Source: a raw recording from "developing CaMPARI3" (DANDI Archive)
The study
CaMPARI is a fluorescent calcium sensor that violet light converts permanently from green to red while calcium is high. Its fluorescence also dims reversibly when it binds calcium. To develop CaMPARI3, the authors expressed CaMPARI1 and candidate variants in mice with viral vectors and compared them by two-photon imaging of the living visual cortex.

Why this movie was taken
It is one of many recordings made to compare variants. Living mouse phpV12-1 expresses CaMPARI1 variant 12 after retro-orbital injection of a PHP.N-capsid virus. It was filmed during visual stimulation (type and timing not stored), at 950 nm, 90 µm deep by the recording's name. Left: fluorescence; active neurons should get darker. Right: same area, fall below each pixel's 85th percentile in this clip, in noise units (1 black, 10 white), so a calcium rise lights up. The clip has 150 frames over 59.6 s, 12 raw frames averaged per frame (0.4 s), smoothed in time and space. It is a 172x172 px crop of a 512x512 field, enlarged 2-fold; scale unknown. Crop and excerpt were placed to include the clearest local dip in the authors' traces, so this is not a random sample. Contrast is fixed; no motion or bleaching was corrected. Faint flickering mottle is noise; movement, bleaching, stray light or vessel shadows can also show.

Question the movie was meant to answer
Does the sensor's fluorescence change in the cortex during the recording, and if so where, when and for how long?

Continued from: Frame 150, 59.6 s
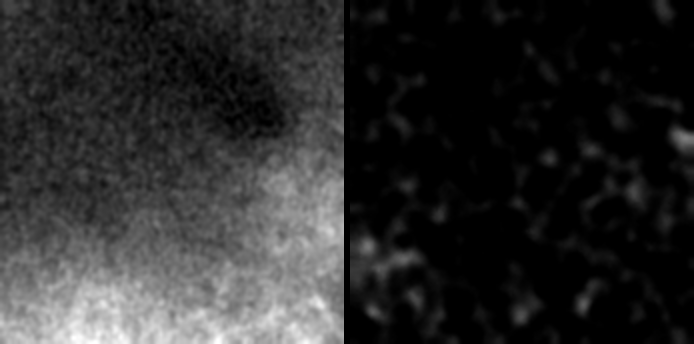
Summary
Neurons in this superficial visual cortex make CaMPARI1 variant 12, which dims when its calmodulin domain binds calcium and brightens as pumps and exchangers remove it. Sensor fills dense neuropil and several somata, including ring-shaped cells with dark nuclei.

For the first 24 s, no soma responded clearly; the lower-left neuropil dimmed weakly near 9 and 18 s. From about 24.5 s, a soma-sized profile beside the dark zone dimmed in place, peaked at 28.0–28.4 s, recovered quickly at first and then slowly, and was near baseline by about 33 s. Calcium entry during a burst of firing, then slower clearance, probably caused this. Neighbouring cells and processes kept their form throughout, so a large change in focus is unlikely.

The lower-left patch, which also contains two ring-shaped cells, dimmed most near 28 s and again near 37, 42, 49 and 57 s. These dips are local. Sideways movement stayed below about one pixel, too little to explain them; local calcium or a small depth shift could. Weak field-wide dimming took nearly equal light from dark and bright tissue, so changing background light is likelier than bleaching or calcium.

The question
Partly. Fluorescence does change. The clearest change is one compact, soma-sized dip beside the dark zone, from about 24.5 to 32 s. At its peak near 28 s the cell is about 12% dimmer in raw brightness, against some 5% around it; about half of the local dip remains at 31 s. It is probably a calcium response, but without a calcium-insensitive marker or stimulus times, this is not proven. A dip about half as large in the same cell near 55–58 s may be a smaller response. The local lower-left dips and the field-wide dimming cannot be assigned to calcium. Because the excerpt was chosen for its clearest dip, it cannot show how often cells respond or how this variant ranks against others.

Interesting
1. The lower-left patch dims near 9, 18, 28, 37, 42, 49 and 57 s, at irregular intervals of about 5 to 10 s; a steady rhythm is not supported. It often recovers within 1 to 2 s, quick against parent CaMPARI1's release half-time of about 2.4 s (PMC6202339). Neuropil in this cortex can respond to gratings more reliably than somata (PMC5519560), so synaptic input is plausible, as is a depth shift. Confidence that the dips are local is fairly high; in calcium, low. Aligning data to stimulus times, with a calcium-insensitive second fluorophore, would test it.

2. The candidate cell's dip climbs for about 3.5 s, loses over a third of its depth within a second, then lingers for about 3 s. Prolonged firing, slow calcium clearance or slow sensor release could set this pace. Confidence in the dip is fairly high, in its exact timing low. Simultaneous electrical recording, or a fast indicator of another colour, would separate these causes.

3. The shared dimming is almost as large in the dark zone as in the brightest tissue, whereas in five other recordings of the dataset the common fluctuation grows with brightness. Stray light, perhaps from the stimulus display, or a drifting detector offset would do this; dilation of a shadowing vessel should act mainly at the shadow. Confidence that it is not calcium is fairly high, in its source low. Running the stimulus with the laser off would test it.

